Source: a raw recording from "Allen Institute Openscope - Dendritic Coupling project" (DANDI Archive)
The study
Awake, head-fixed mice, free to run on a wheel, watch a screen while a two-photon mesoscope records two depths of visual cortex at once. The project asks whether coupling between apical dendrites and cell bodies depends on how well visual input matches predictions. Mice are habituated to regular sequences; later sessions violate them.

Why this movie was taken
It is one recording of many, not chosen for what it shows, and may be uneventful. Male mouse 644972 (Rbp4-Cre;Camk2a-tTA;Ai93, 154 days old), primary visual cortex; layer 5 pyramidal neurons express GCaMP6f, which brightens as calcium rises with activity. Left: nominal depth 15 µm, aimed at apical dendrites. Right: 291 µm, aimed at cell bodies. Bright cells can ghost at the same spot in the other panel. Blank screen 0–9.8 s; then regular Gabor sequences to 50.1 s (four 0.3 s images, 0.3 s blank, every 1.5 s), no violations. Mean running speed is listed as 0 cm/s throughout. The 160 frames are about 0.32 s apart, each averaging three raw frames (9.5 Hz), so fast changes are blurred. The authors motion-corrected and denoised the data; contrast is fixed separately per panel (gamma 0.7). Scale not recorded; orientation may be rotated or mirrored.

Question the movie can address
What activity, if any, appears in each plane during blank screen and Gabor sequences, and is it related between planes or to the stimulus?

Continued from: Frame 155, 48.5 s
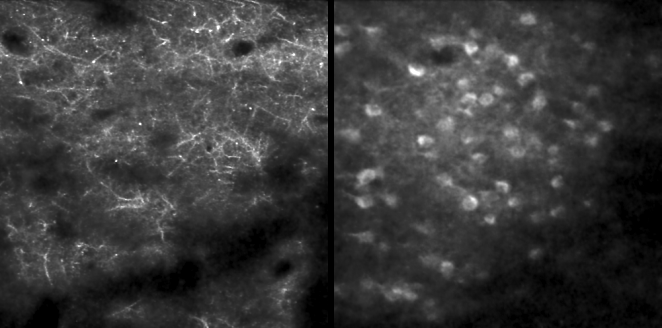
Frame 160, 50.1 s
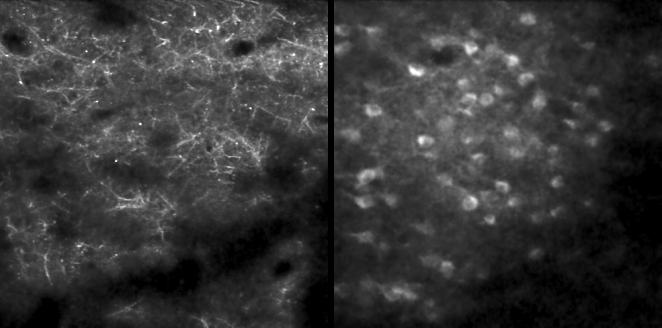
Layer 5 cells and tuft branches show one last loosely timed bout of activity. A dendrite at the field's edge, already rising at 48.5 s, more than triples in brightness at 48.8 s, is still strong at 49.2 s and is near baseline by about 49.8 s. One soma rises at 48.8 s, peaks at 49.2 s and recovers quickly. Another, farther out, appears clearly only at 49.2 s, peaks at 49.5 s and then dims. The deep site matching the dendrite stays dark, so ghosting is unlikely. The tuft peaks before the somata, which could reflect dendritic input or a dendritic spike, but separate cells firing independently would look the same.

The dendrite starts rising in the blank before the sequence that begins near 48.8 s, so that sequence cannot have triggered it; edge branches also fired before any images, at 8.8 s. Across the recording, both compartments show sparse, brief events on top of a diffuse signal that rises and falls together in the two planes, under blank screen and images alike. Events in the two planes coincide somewhat more often than expected by chance, most clearly when weaker events are counted. This suggests shared network drive, without demonstrating soma–tuft coupling in any one cell or a response that repeats with the sequences.

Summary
Layer 5 pyramidal neurons combine local input near the soma with layer 1 input to the apical tuft. In other work, backpropagating spikes and dendritic calcium spikes link the two sites. Here GCaMP6f reported sparse, brief calcium events in both compartments, most decaying within about a second, while the mouse sat still. Beneath them, a diffuse signal rose and fell together in both planes (correlation 0.92), by about a quarter at 6.9 s and to about 18% below its usual level at 39.1 s. Before any images, single somata fired at 0.3, 4.4 and 5.4 s, a forked tuft branch flared at 5.4 s, scattered somata and an edge branch at 6.6–6.9 s, and an edge dendrite at 8.8 s. Shortly after Gabor onset, several somata and a deep process brightened at 10.1–10.4 s, but the next sequence brought no repeat. One soma fired at 14.2 s and strongly at 18.6 s. Tuft and somatic events coincided at 22.4, 27.7, 29.9, 46.0–46.3 and 47.6 s, while tuft events at 35.3, 38.1, 39.7, 41.9 and 45.1 s had no clear newly active somatic partner. At 36.9–37.2 s the deep process lit up with a soma and finer branches, without a tuft flare. By 50.1 s both planes were near their starting state.

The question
The movie answers this partly. It clearly shows sparse activity in both planes, under blank screen (5.4, 6.9, 8.8 s) and during Gabor sequences. The planes are related at the population level: their diffuse signals move together, too strongly for ghosting between panels, which was usually below a tenth. Discrete events also coincide somewhat more often than chance, though this excess weakens when only the strongest events are counted. A contribution of focus or brain movement to the diffuse signal cannot be fully excluded. Relation within single cells is unresolved, because no branch can be traced to a soma; tuft events without a visible soma (35.3, 39.7 s) most likely have parents outside the deep plane, since in other V1 work nearly all tuft events were seen in the soma and about 40% of somatic events failed to reach the distal tuft [PMC6974354]. Stimulus locking is not demonstrated: the 10.1 s response did not recur reliably, and folding the diffuse signal over the 1.5 s sequence shows no response, although one of about 4% would have been detected. The 22.4, 29.9, 41.9 and 46.3 s events share a sequence phase that often passed quietly. Weak or cell-specific tuning remains possible.

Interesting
First, the diffuse signal of layer 1 and the deep plane rose and fell together, with no consistent relation to the images and with its largest rise during the blank screen. Shared internal state, such as arousal, could drive it. Confidence is high in the co-fluctuation, moderate that it is mostly calcium. Pupil tracking, a calcium-insensitive co-label and a correction for axial motion would test this.

Second, at 36.9–37.2 s a deep process brightened with a rounded soma and finer branches around it, whereas at 10.4 s the process doubled in brightness with little somatic change. It may be one neuron whose dendrites and soma were engaged to different degrees, or two different cells. Confidence is high for both events, moderate for soma and process belonging together. A z-stack or single-cell fill would test parentage.

Third, calcium filled only some neighbouring tuft branches at 39.7 and 45.1 s. This could mean local dendritic spikes, or firing of a cell only partly in the plane, which the rarity of branch-specific events in single V1 tufts favours [PMC6974354]. Confidence is moderate for the spatial restriction, low for mechanism. Fast volumetric imaging of sparsely labelled cells, with NMDA-receptor block in layer 1, could separate these.

